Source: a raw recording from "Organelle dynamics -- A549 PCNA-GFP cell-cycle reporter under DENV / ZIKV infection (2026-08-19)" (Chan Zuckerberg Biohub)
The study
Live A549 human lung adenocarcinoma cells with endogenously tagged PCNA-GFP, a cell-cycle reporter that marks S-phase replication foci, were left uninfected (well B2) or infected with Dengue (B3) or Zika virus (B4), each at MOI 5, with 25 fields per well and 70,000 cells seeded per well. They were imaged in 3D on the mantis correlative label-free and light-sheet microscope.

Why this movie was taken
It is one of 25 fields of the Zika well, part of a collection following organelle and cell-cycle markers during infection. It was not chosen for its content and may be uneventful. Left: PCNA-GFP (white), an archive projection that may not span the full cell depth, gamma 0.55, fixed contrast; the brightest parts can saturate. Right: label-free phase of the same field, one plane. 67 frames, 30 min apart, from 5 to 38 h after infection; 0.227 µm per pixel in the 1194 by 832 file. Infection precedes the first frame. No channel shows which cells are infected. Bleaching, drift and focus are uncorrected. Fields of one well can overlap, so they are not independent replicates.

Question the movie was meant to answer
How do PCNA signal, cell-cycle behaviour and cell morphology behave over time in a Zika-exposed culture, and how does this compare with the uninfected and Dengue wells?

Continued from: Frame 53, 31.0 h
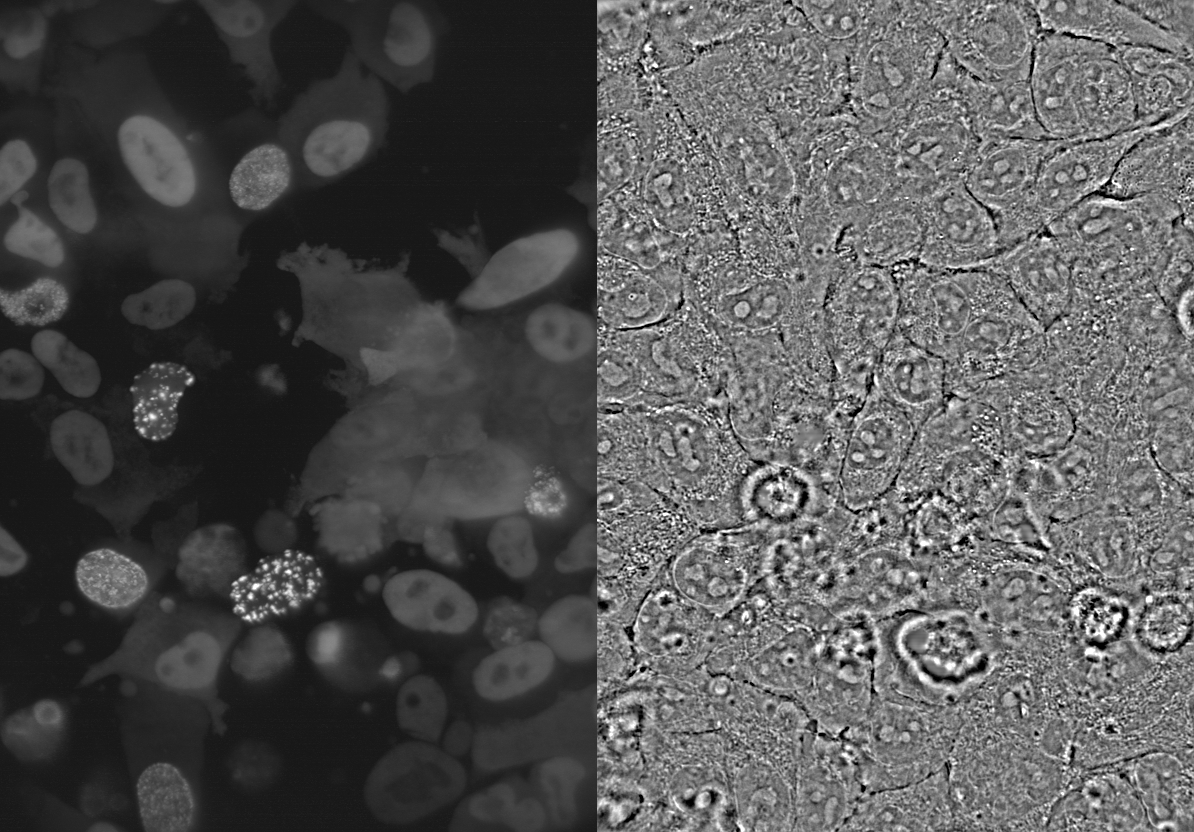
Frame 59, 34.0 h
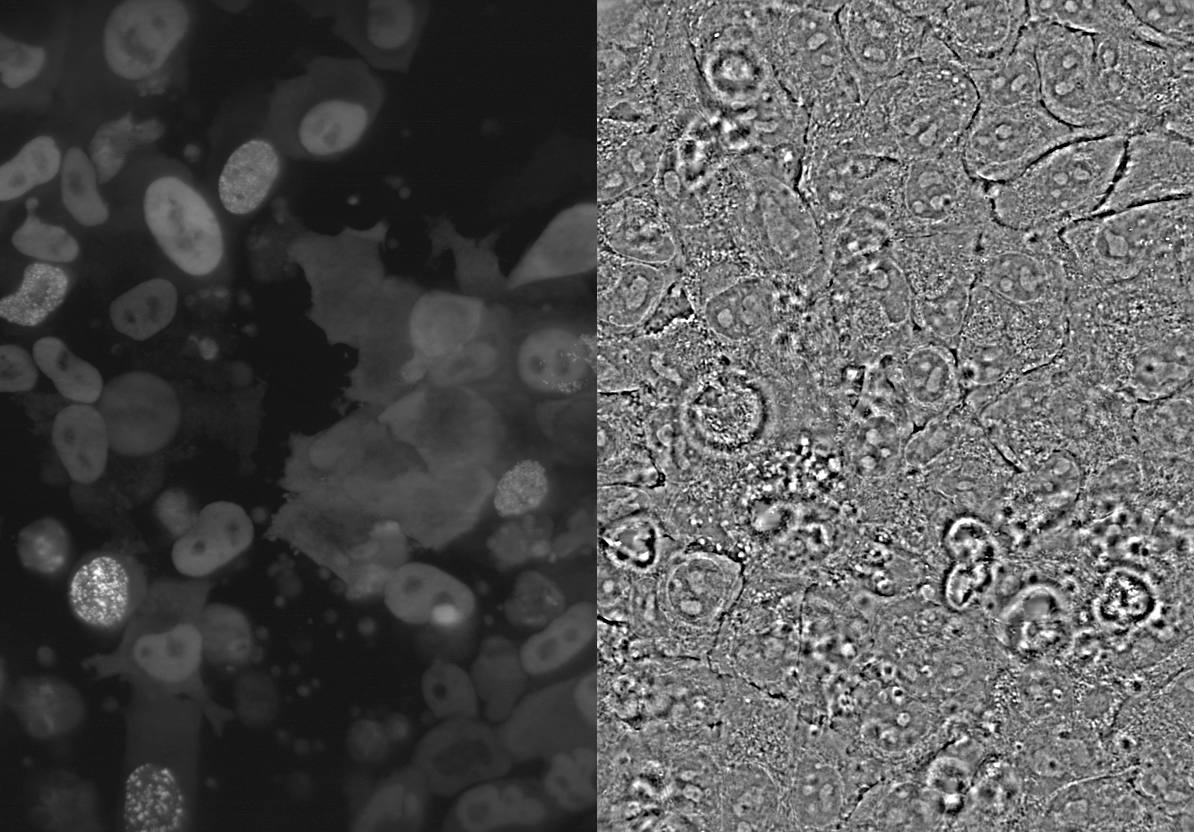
S phase, G2 and mitotic entry stay coupled while deaths accumulate. The irregular nucleus left of centre drops its large PCNA clusters for a few dots between 31.0 and 31.5 h, so it was finishing S and its indented shape did not mean collapse. It loses the last dots by 32.5 h, stays indented, and by 33.5 h its PCNA is dispersed through a smooth, round, unblebbed cell. That favours envelope breakdown after 1–2 h of G2, although no daughters are visible yet.

The formerly kidney-shaped nucleus unloads its clusters by 32.0 h, about 16 h after it entered S and the longest S phase followed here, then stays smooth and intact beside debris, probably in G2. The lower-left nucleus coarsens its foci toward late S. The small right-hand nucleus keeps its foci for 3 h and becomes a regular oval, favouring S entry over dying.

A left-edge cell nearby breaks into PCNA-containing globules by 32.5 h, an upper-left cell turns granular, and debris spreads at lower right. Zika injury could explain these deaths, but infection remains unmarked. The central sheets still hold largely cytoplasmic PCNA, suggesting slow or incomplete nuclear import, though overlapping cells blur this.

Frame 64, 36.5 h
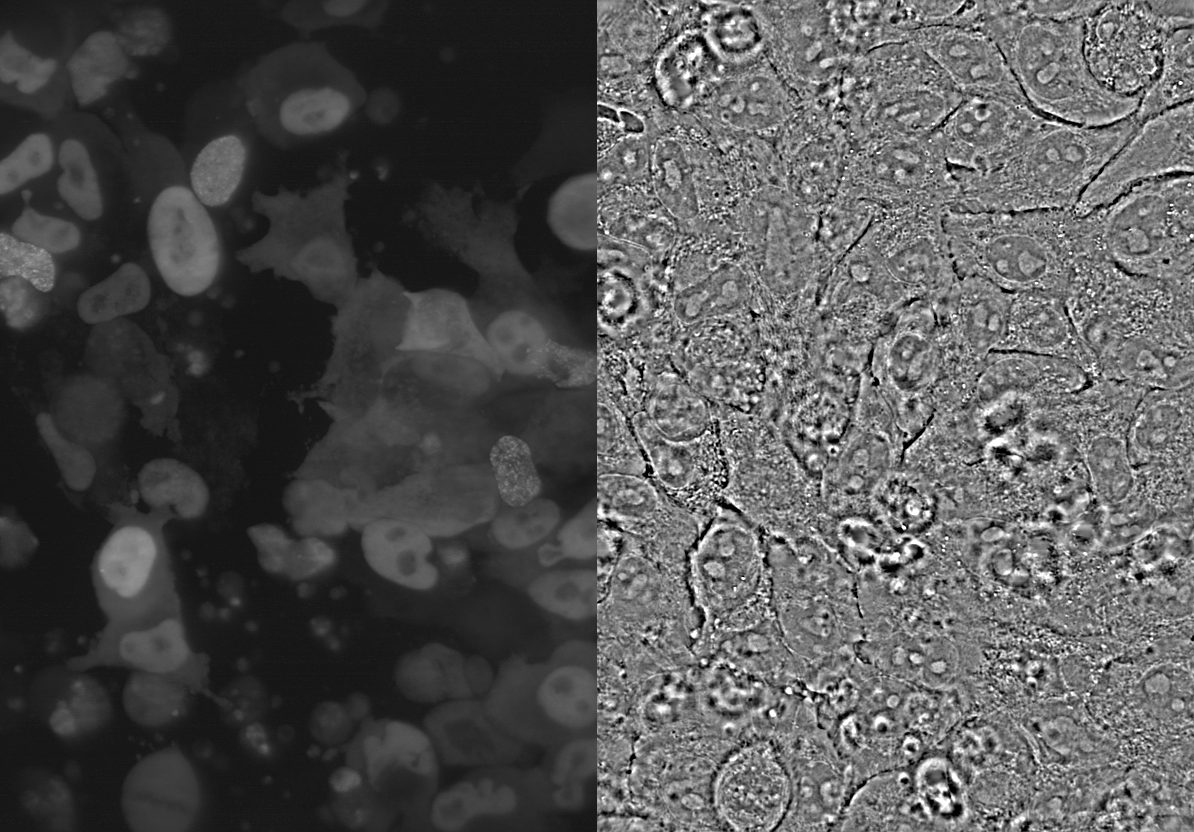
Mitosis and S-phase exit continue while another cell dies. The round cell left of centre splits into two bodies by 34.5 h, confirming envelope breakdown at 33.5 h. The daughters respread by 35.0 h, but their dim PCNA is still not clearly nuclear at 36.5 h, so import may again be slow. The bottom-left nucleus loses its foci by 34.5 h, about 13.5 h after they appeared; at 36.5 h its PCNA fills a round cell crossed by a clamp-poor line, probably the metaphase plate, after about 2 h of G2. The late-S nucleus above it concentrates PCNA into coarse clusters by 35.0 h, then keeps only a few dots at 35.5 h as clamps unload.

The formerly kidney-shaped nucleus is still undivided, 4.5 h after its foci went. That is longer than the 1–3 h of most cells here but close to the 4 h that a right-hand cell spent before dividing at 28.5–29 h, so it is a slow G2 and not evidence of arrest.

Near the left edge, a smooth nucleus disappears between 34.5 and 35.0 h as granular bodies appear, probably apoptosis. The adjacent S-phase nucleus becomes distorted but keeps its foci, so its forks remain loaded. Zika's role remains untested here.

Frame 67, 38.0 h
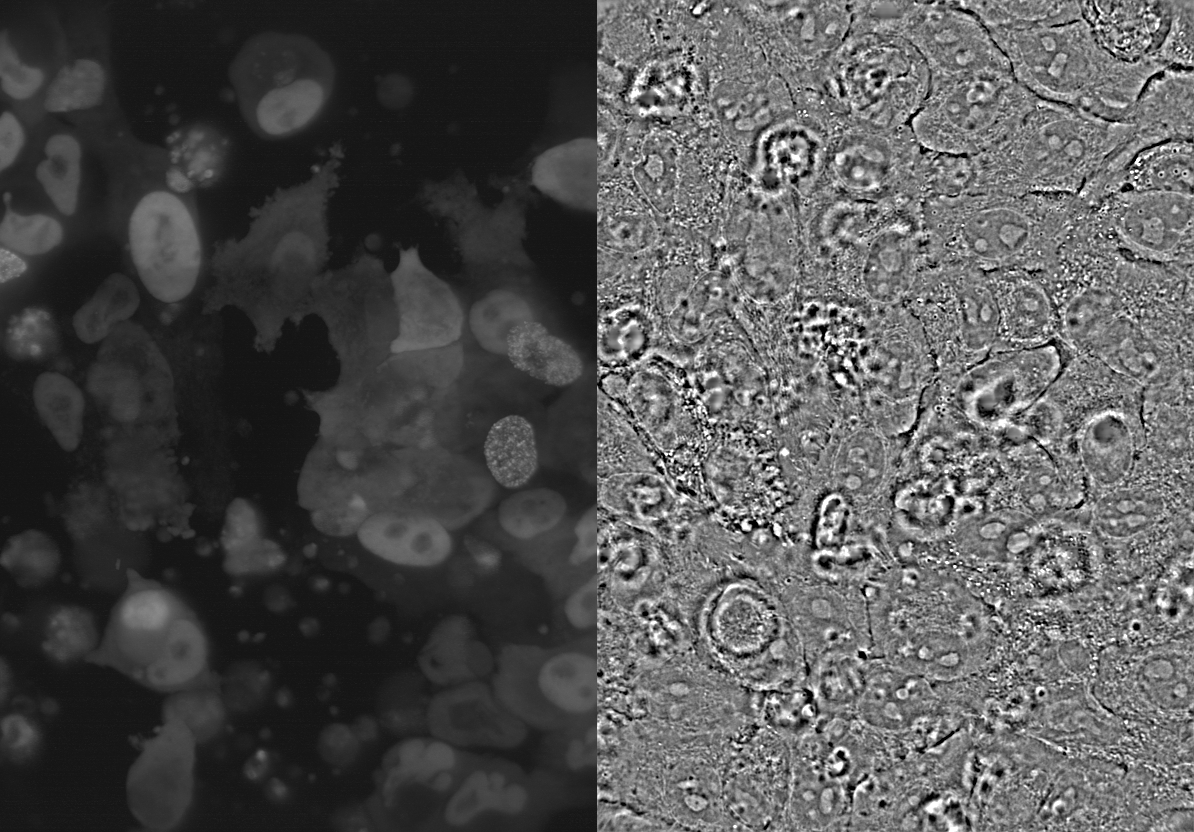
Death and division again occur within one cell's reach. The upper-left S-phase nucleus, with dense fine foci for about 13 h, breaks into PCNA-filled globules by 37.0 h, within 30 min, as its cell turns into a grape-like cluster that then compacts, consistent with apoptosis during replication. A cell without detectable PCNA fragments just below it, so death is not limited to reporter-positive cells.

The formerly kidney-shaped nucleus finally divides. It loses its boundary by 37.0 h, about 5 h after its clusters went, in a smooth round cell; two dim bodies follow by 37.5 h and respread with blebs, probably daughters. Its G2 was therefore slow, not arrested. The bottom-left mitotic cell also respreads, though a second daughter is unclear.

The upper-central cell, sister of the nucleus that just died, has shown no foci since their division at 17 h. It now rounds and turns granular, its oval nucleus pushed to one side and slightly indented; swelling vacuoles could do this, as ER-derived vacuoles form in Zika-infected cells (PMC6971992). The bright lower-left nucleus shrinks as its cell rounds, 2.5 h after leaving S: mitotic entry or early death. Right-hand nuclei keep replicating. Attributing any of this to Zika requires the uninfected well.

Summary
PCNA is loaded onto chromatin at replication forks and unloaded when copying ends, so these A549 cells report S phase as foci, G1 or G2 as smooth nuclei, and mitosis as PCNA spread through a rounded cell. From 5 to about 20 h the culture cycled normally: fine foci coarsened into late-S clusters, often vanished within 30–60 min, and most followed cells divided after 1–3 h of G2. G1 varied from about 3.5 h to at least 10 h. S lasted 10–11 h in three early cells and 12.5–16 h in four later ones, and two late G2 phases of 4–5 h still ended in mitosis.

One cell died at 15.5 h. From 21 h death became frequent, first in a cluster left of centre, then more widely, as cells turned granular and broke into PCNA-filled globules. It struck S-phase cells, foci-free cells and cells without detectable PCNA. Neighbours kept replicating and dividing, with daughters appearing around 29, 29.5, 34.5 and 37.5 h. By 38 h debris was widespread.

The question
The movie answers this partly. Nuclei with clear foci number about 9 at 5 h, 10 at 11.5 h, 15 at 17 h, 13 at 22.5 h, 7 at 29.5 h and 3 at 38 h. No culture-wide arrest is visible. The comparison cannot be made from this movie alone, but other fields of the dataset help. In three uninfected fields S phase also waxes and wanes: in one, nearly all nuclei held foci at 17–20 h and about 4 of 25 at 38 h; there, S lasted 14–19 h in three followed nuclei, and some stayed smooth for 6.5 to over 12 h afterwards. Fewer foci, long S or slow G2 are therefore not specific to Zika. Granular death is different: rough, refractile texture rises from 1.5% to 8.5% of this field and from 1.3% to 10.5% of a second Zika field, peaks near 15% in one Dengue field, and stays at 3.5% or less in the uninfected fields. That fits virus-induced injury. It comes from one well per condition with unequal crowding and no infection marker, so the cause is not proven.

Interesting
1. Nuclear PCNA returns slowly in late daughters. Daughters re-formed PCNA nuclei within about 1–2 h before 20 h, whereas several after 29 h still lacked clear ones at least 1.5–2 h after division. Uninfected daughters born at 26–29 h took about 1–2 h. Import or envelope repair may be impaired. Confidence is moderate, since overlapping cells blur the projection. Test with a lamin marker and an import reporter, timed from anaphase in all wells.

2. Sisters often diverge. Of the pair born at 17 h, one entered S at 23.5 h and died in S at 37 h; the other showed no foci for 21 h, and its nucleus is pushed aside at the end. Of the 6 h pair, one died at 15.5 h as the other entered S; the 7 h pair entered S together. In other cells, inherited DNA damage and p21 can hold daughters in G1 (PMC5364389). The tracking is fairly certain, the cause unknown. Test with p21 and infection reporters.

3. Early deaths cluster while adjacent forks persist. Local viral spread, neighbour stress or shared ancestry could cause this. Clustering is moderately certain, its cause unknown. Test with an infection reporter, lineage tracking, caspase sensor and spatial statistics against uninfected fields.

